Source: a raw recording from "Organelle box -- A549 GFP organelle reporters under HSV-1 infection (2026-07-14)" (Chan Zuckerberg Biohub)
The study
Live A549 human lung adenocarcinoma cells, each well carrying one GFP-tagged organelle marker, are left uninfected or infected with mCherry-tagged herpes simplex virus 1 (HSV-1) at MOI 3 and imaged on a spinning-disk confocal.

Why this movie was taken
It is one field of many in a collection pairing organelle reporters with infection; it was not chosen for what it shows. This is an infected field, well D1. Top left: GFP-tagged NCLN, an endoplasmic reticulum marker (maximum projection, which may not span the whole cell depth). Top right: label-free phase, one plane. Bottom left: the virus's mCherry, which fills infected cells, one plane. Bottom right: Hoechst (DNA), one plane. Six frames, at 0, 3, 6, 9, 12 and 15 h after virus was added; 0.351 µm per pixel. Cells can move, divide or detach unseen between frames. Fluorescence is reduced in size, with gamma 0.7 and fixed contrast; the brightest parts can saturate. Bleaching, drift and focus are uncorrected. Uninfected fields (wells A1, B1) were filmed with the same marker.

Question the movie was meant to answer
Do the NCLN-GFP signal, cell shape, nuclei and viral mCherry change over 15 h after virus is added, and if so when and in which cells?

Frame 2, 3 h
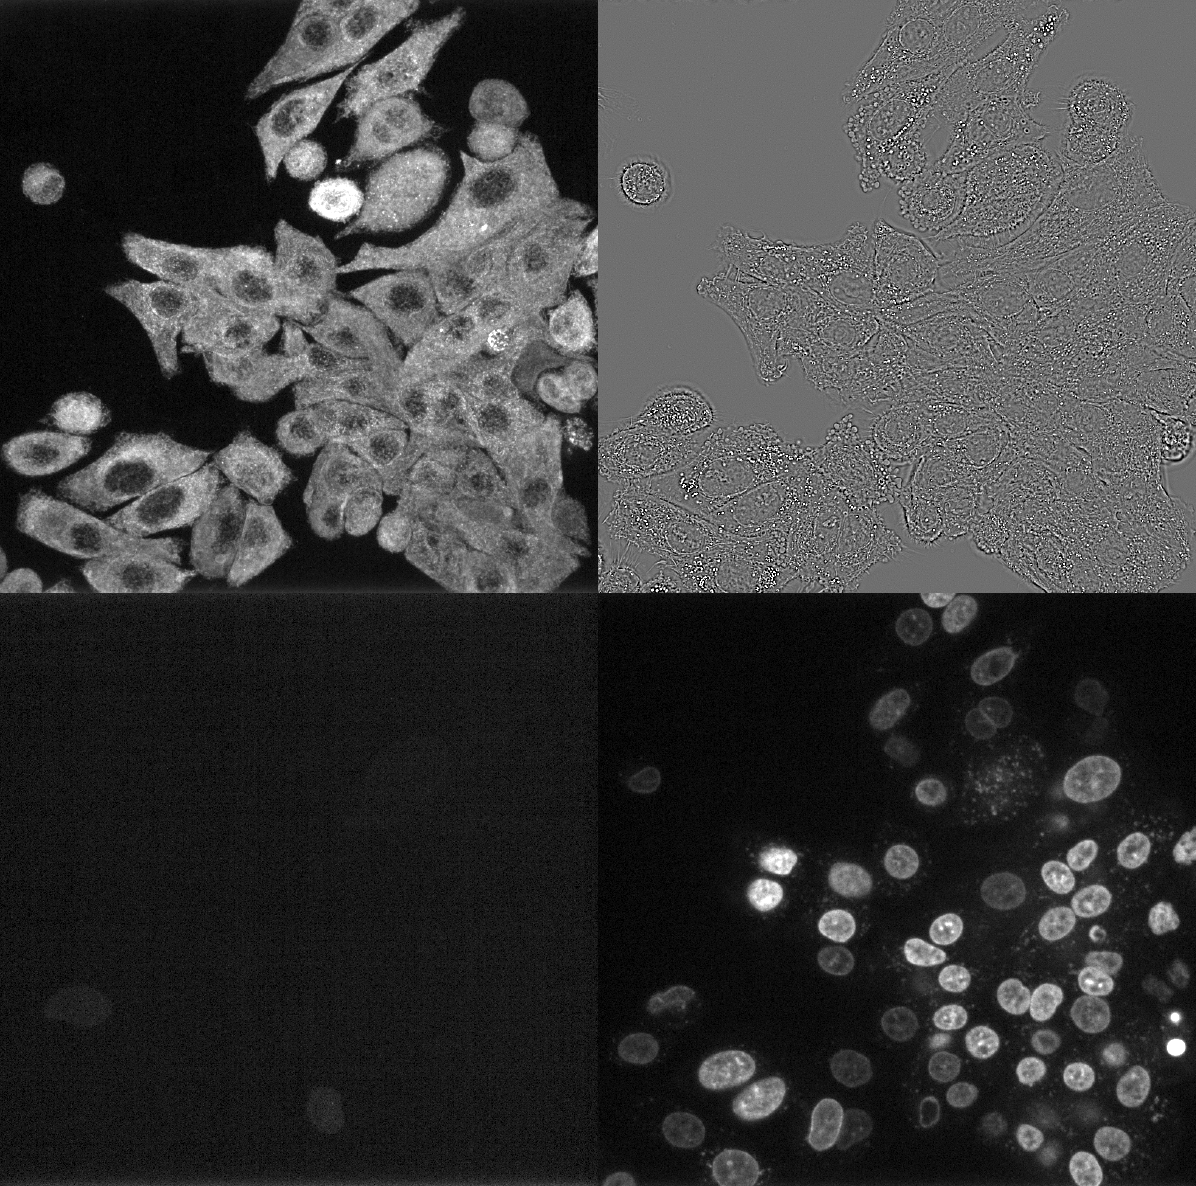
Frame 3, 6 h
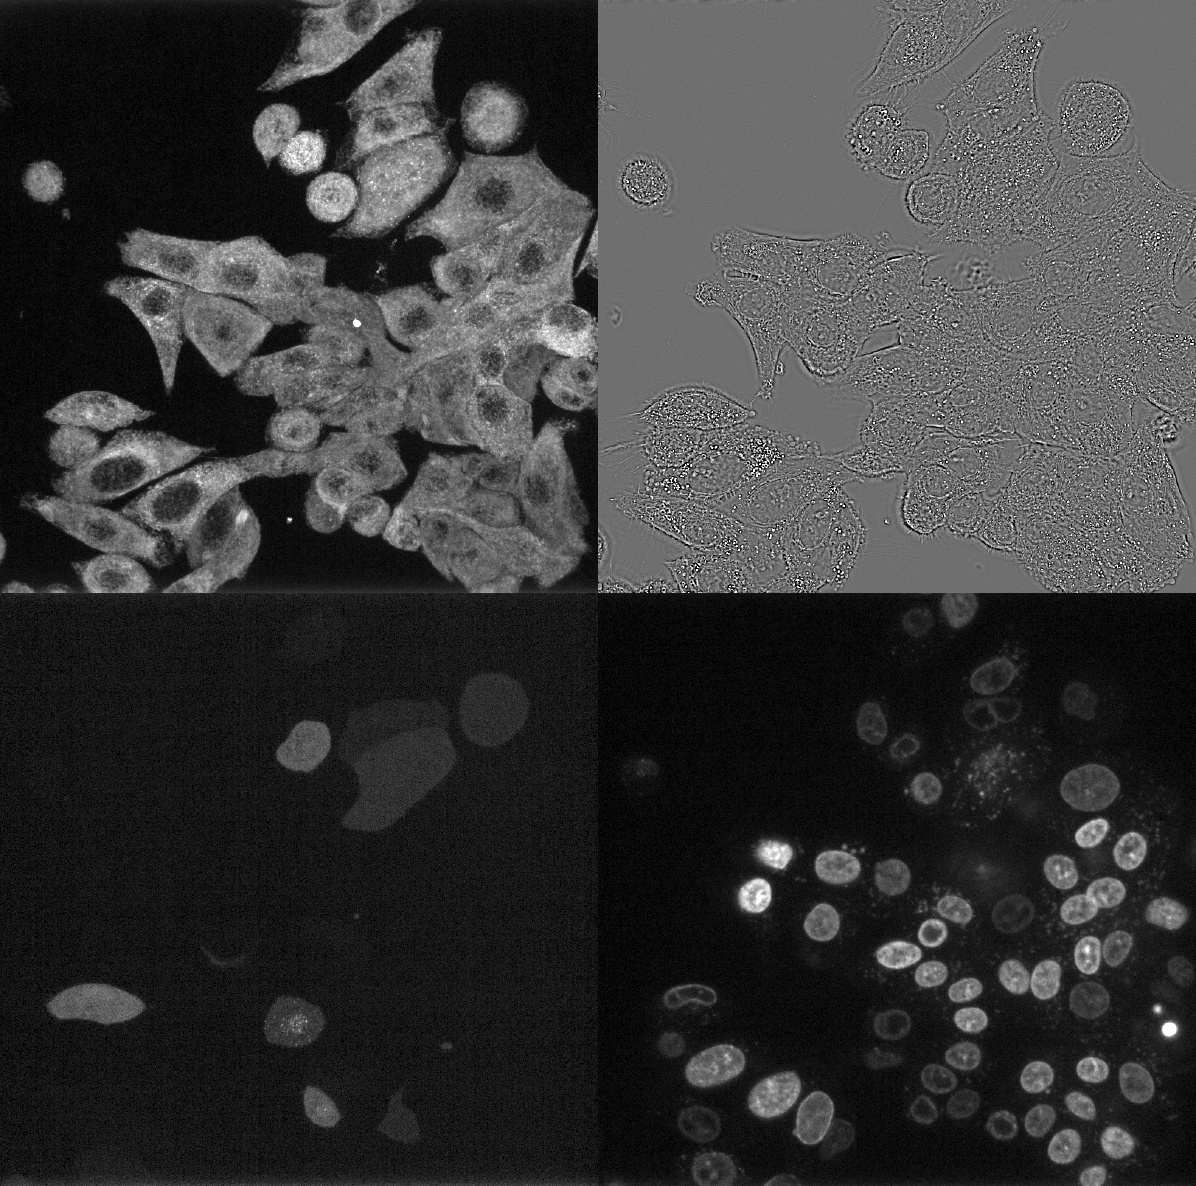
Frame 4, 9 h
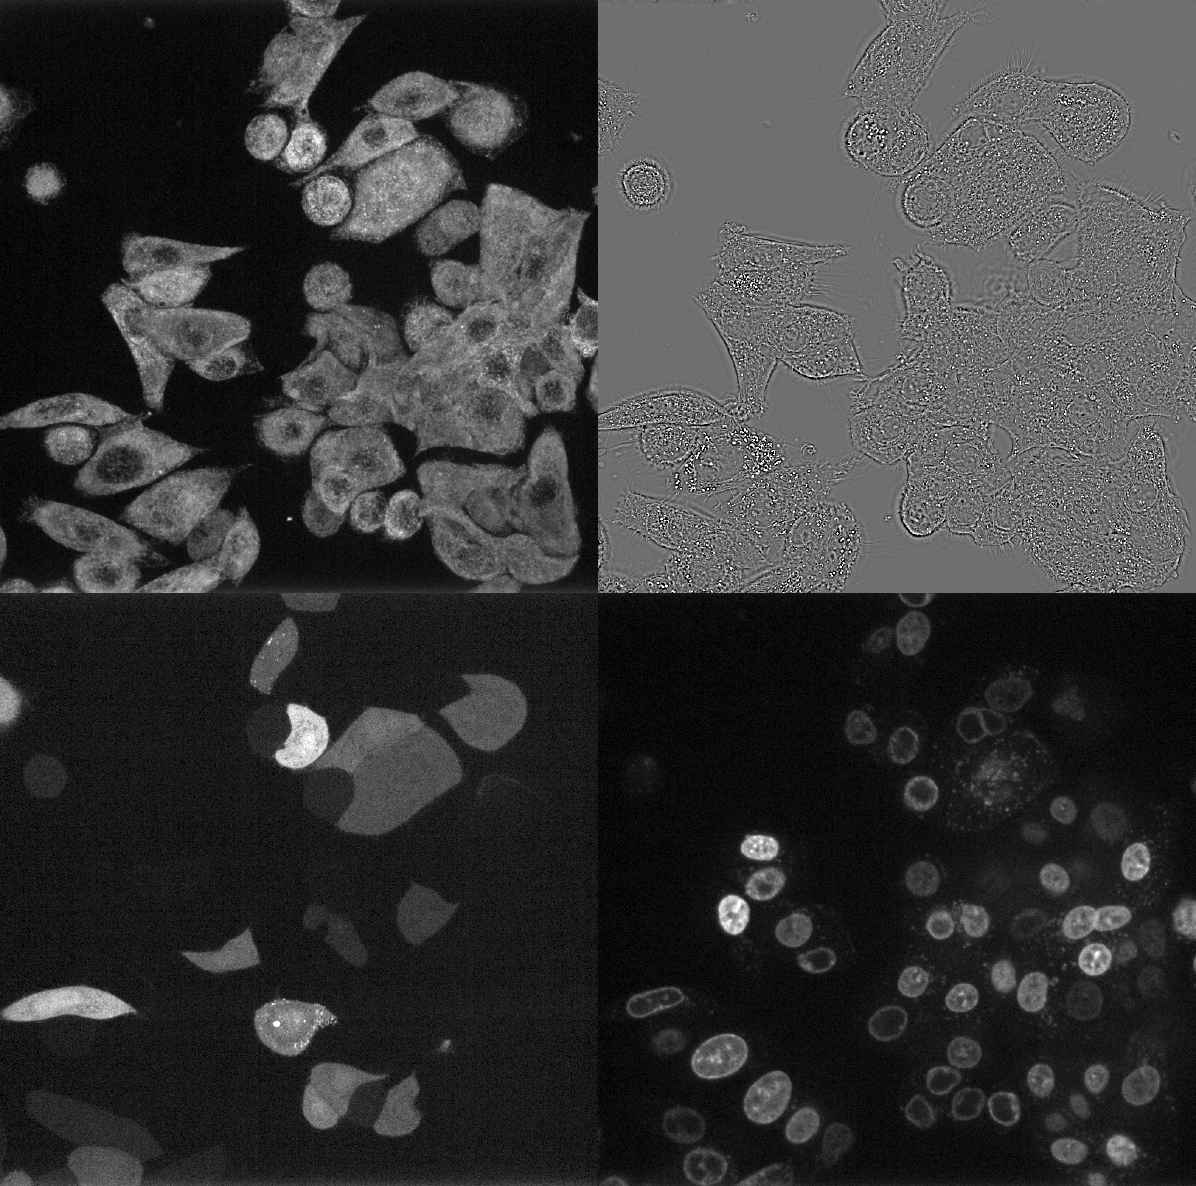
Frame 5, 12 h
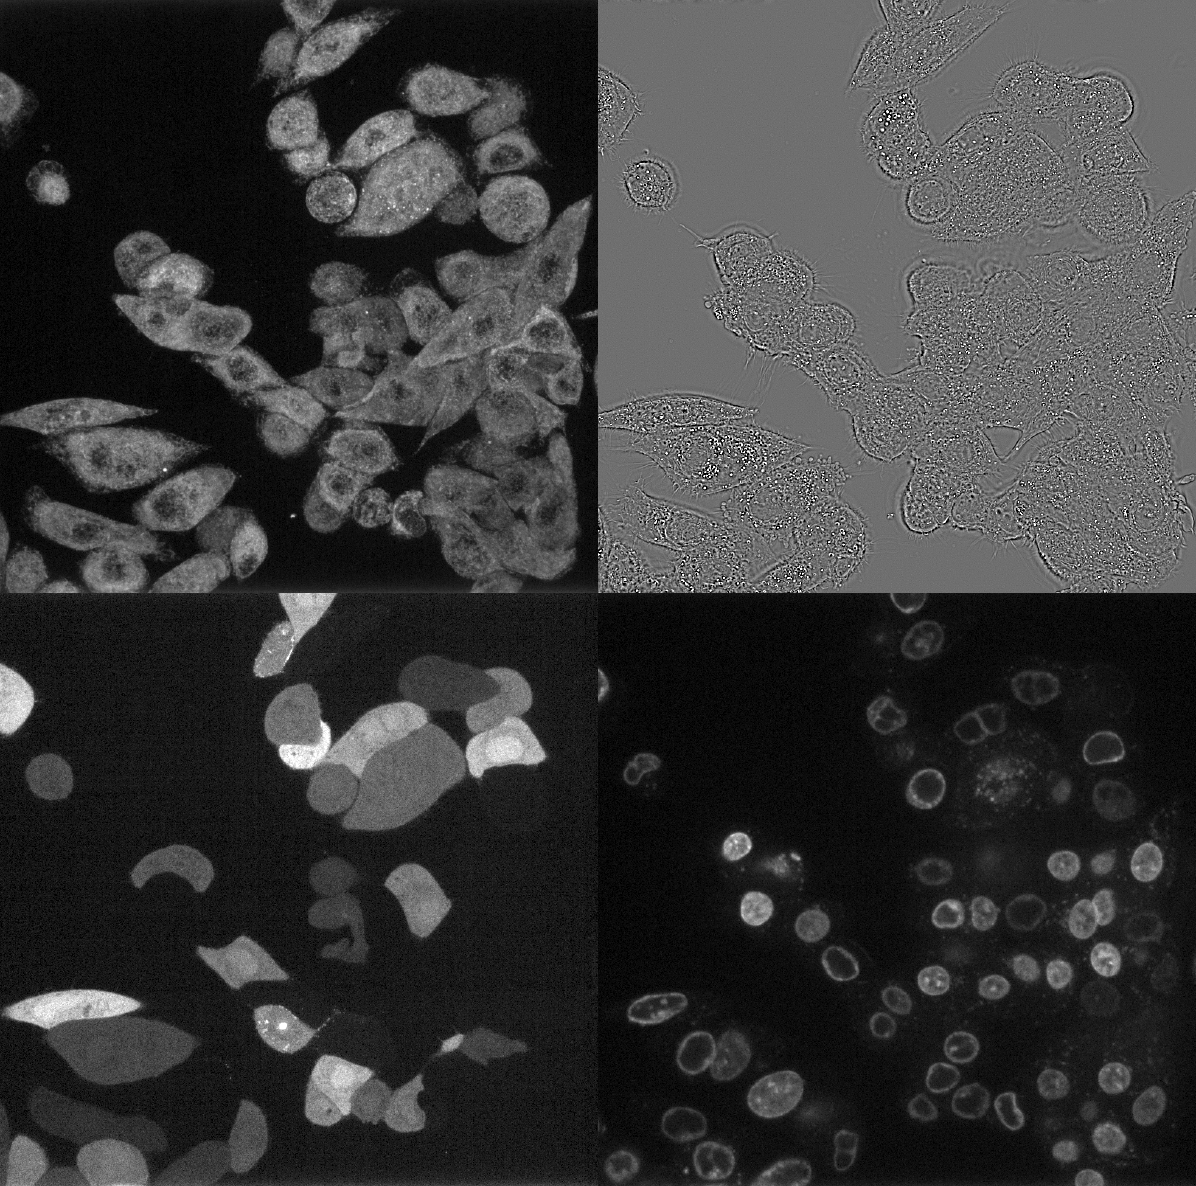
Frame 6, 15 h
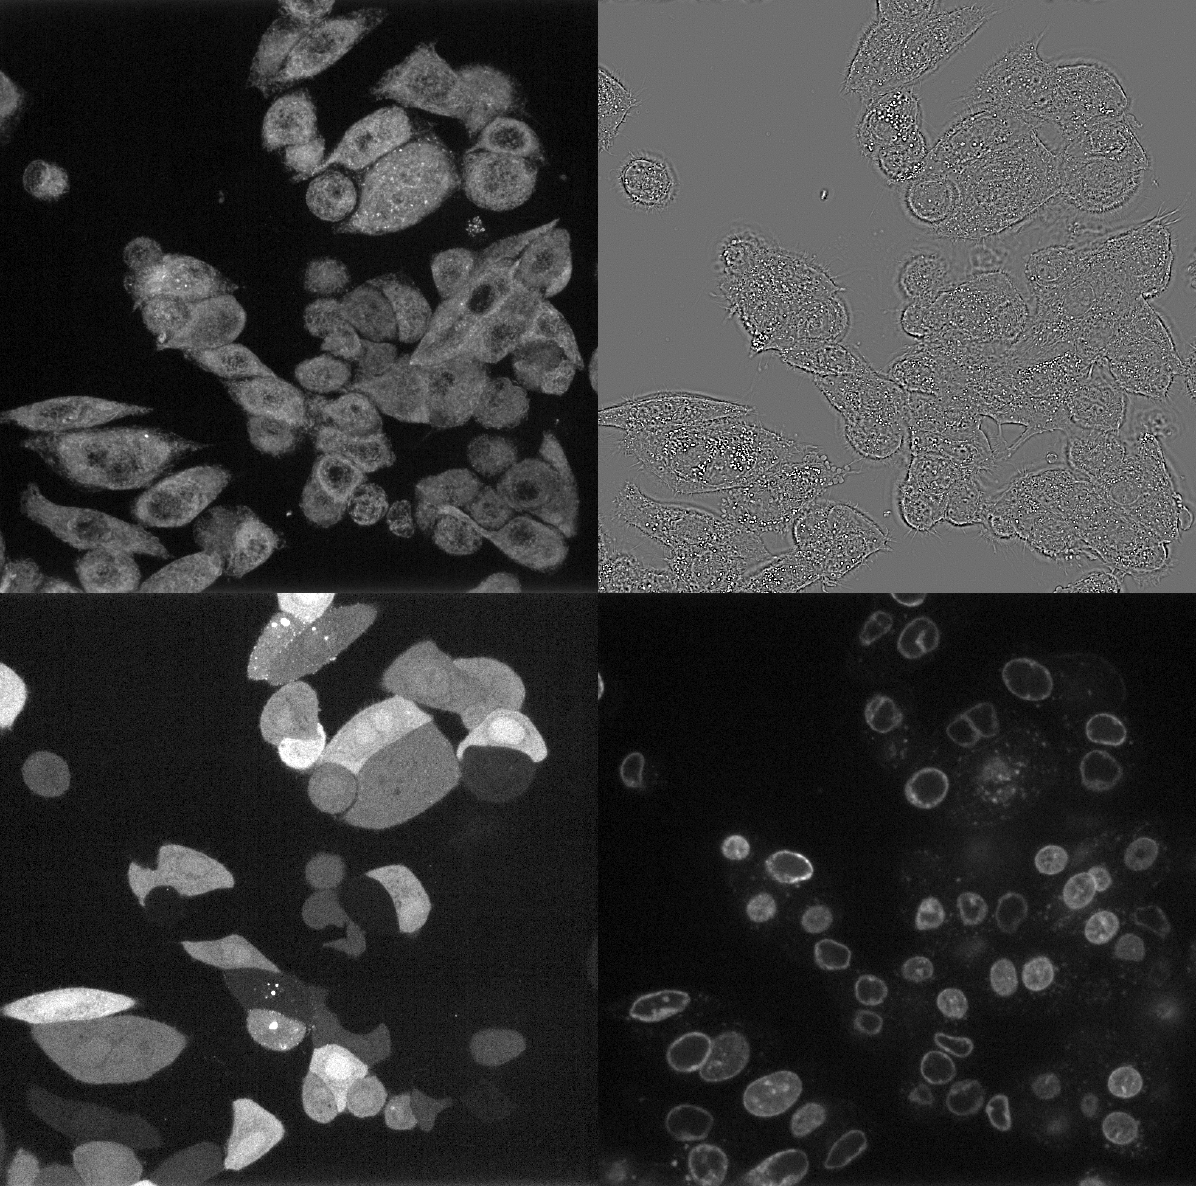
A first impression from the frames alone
Cells without viral mCherry lose NCLN-GFP as much as positive cells. Seen: the NCLN signal falls across the field in positive and negative cells alike. By my notes the field sum is about 60% below 0 h at 15 h, the flat negative right side loses about half, and uninfected fields lose much less (about 18-31% in flat regions). Flat cells do not round beyond the projected depth, so rounding explains this region poorly. Known: host shutoff can start from the Vhs nuclease carried in by the virion. Inference: negative cells may carry virions or abortive genomes, may respond to interferon or other signals from infected neighbours, or may degrade this translocon-associated protein. Extra bleaching or uneven illumination is still possible.

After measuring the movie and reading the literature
Red-negative cells in infected wells lose ER signal
In wells given herpes virus, cells showing no viral red fluorescence still lost their green ER-marker signal faster than cells in uninfected wells, possibly because they had been infected without (or before) turning red, but the cause was not tested and focus or thickness effects are not fully excluded.

What was not tested comes first. No shutoff-defective virus, inactivated inoculum, genome stain, translation measure or second marker is available, and cell thickness and illumination were not measured. The fall in signal is seen; its cause is inferred.

A549 cells carrying GFP-tagged NCLN, an ER protein, were given HSV-1 that fills infected cells with mCherry. I tracked nuclei and compared the GFP around each with the same cell at 0 h. Of 65 tracked cells still mCherry-negative at 6 h in three infected fields (two wells), 64 had lost more than the median uninfected cell and 55 lay below the uninfected 10th percentile. Field medians were 0.69-0.70 against 0.88-1.10 in three uninfected fields (two wells). In the right side of the main field, where the first reader looked, 11 of 11 negatives at 9 h stood at 0.49-0.68. By 15 h negatives (0.51 and 0.68, six cells) resembled positives (0.50-0.56).

Several measurements temper this. Starting from 3 h, only 29 of 74 cells lie below the uninfected 10th percentile at 6 h, although 21 of 31 do at 9 h. One control brightens 21% between the first frames. An untracked pixel measure barely separates the groups at 15 h. In the main field GFP and Hoechst losses correlate between cells (rho 0.61), as focus or light loss would give, though not in five other fields. The maximum projection may not span the cells, and infected sheets retract. I judge that such effects contribute but are unlikely to explain the whole difference: it survives different mCherry cutoffs, matched starting brightness and stable nuclear area.

Are negative cells simply not yet red? Partly. Of 57 negatives at 6 h with a known later state, 33 turned red and 24 did not by 12 h or later; in the main field only 6 of 18 turned. Both groups dimmed, and their difference was not significant (0.63 and 0.76). Distance from a red cell made no difference. The best account is host shutoff in exposed cells, visible or not: Vhs carried in the virion removes about 30% of host mRNA per hour from early infection (PMC7925104), and reporter-negative exposed cells can hold viral transcripts (PMC6570482). I put this at 55%. Bystander signalling and optical causes remain open.

No paper accompanies the data. Left as new is only the live, per-cell decline of NCLN-GFP in cells without visible viral mCherry.

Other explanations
1. Bleaching, lamp or focus alone: about 17% as the main cause. For: uninfected tracked cells lose 12-19% by 15 h; A_1_8 rises 21% from 0 to 3 h; starting from 3 h shrinks the 6 h gap (0.83-0.86 v 0.88-0.96); in the main field GFP and Hoechst losses correlate cell by cell (rho 0.61, p=0.0015), as a shared optical loss would give. Against: no such correlation in the other five fields; all three infected fields are lower than all three controls; 9 h/3 h gap persists; similar left and right. Illumination was not measured.
2. Thickness or shape, including height outside the projection: about 13%. For: infected sheets retract and area per nucleus drops to 0.91/0.63/0.65 against 1.02/0.98/1.09, so geometry changes. Against: contraction should concentrate GFP rather than dilute it, unless part of the cell leaves the projected depth; negatives with stable nuclear area show the same loss; main-field flat cells dim without rounding. Thickness was not measured.
3. Signals to uninfected bystanders: about 12%. For: many main-field negatives never turn red. Against: no gradient from red cells and loss by 3 h; a well-wide signal or something in the inoculum would show no gradient and is not excluded.
4. Selective NCLN degradation: about 3%; not testable with one marker.

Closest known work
Nearest opened: PMC7925104 (passages): Vhs delivered in the tegument, about 30% of host mRNA lost per hour from early infection. Same: loss of host expression early. Differs: bulk RNA in fibroblasts, no live protein reporter.
PMC6570482 (passages): most HSV-1-exposed cells hold some viral transcripts, so low-expressing and ICP4-negative cells are called abortively infected. Same: reporter-negative is not unexposed. Differs: fibroblasts at 5 h, no host-protein decay.
PMC7539533 (passages): temporal proteome, many host proteins reduced, mostly late; NCLN not in main text, tables not seen.
PMC7948757 (passages): two-colour HSV-1 stages and organelles; nothing on ER-marker loss in passages searched.
PMC7273502 (passages): proteomes; no NCLN in main text.
PMC7235440, PMC9327678 (not opened): Vhs shutoff review; Vhs-GFP virus.
Left as new: only the live, per-cell decline of NCLN-GFP in cells without visible viral mCherry.

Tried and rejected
My first reading, that negatives are mostly not yet red, was narrowed: it holds in D_1_9 (16 of 21 turned) and C_1_1 (11 of 18) but not in the main field (6 of 18). Pixel masks: crude, groups nearly overlap. Spatial gradient: none. Left-right illumination: not supported. Hoechst as a reference channel: it also falls more in infected negatives (0.61/0.43/0.37 v 0.84/0.69/0.73 at 6 h); single plane and dye-dependent, so it counts mildly against my reading and cannot decide. Mitosis counting by brightness: unreliable. Pooled cell-level p values (to 1e-24) overstate certainty because cells share fields and A_1_8 dominates the controls. Projection, averaging and excerpting: the maximum projection can miss height and reports the brightest plane, so it could create part of the loss; gamma was undone; gaps of 3 h limit tracking, and only tracked cells are counted (24 of 60 starting nuclei at 6 h in the main field). Only seven main-field tracks were checked by eye: one turned weakly red by 15 h and two hover at the mCherry cutoff.

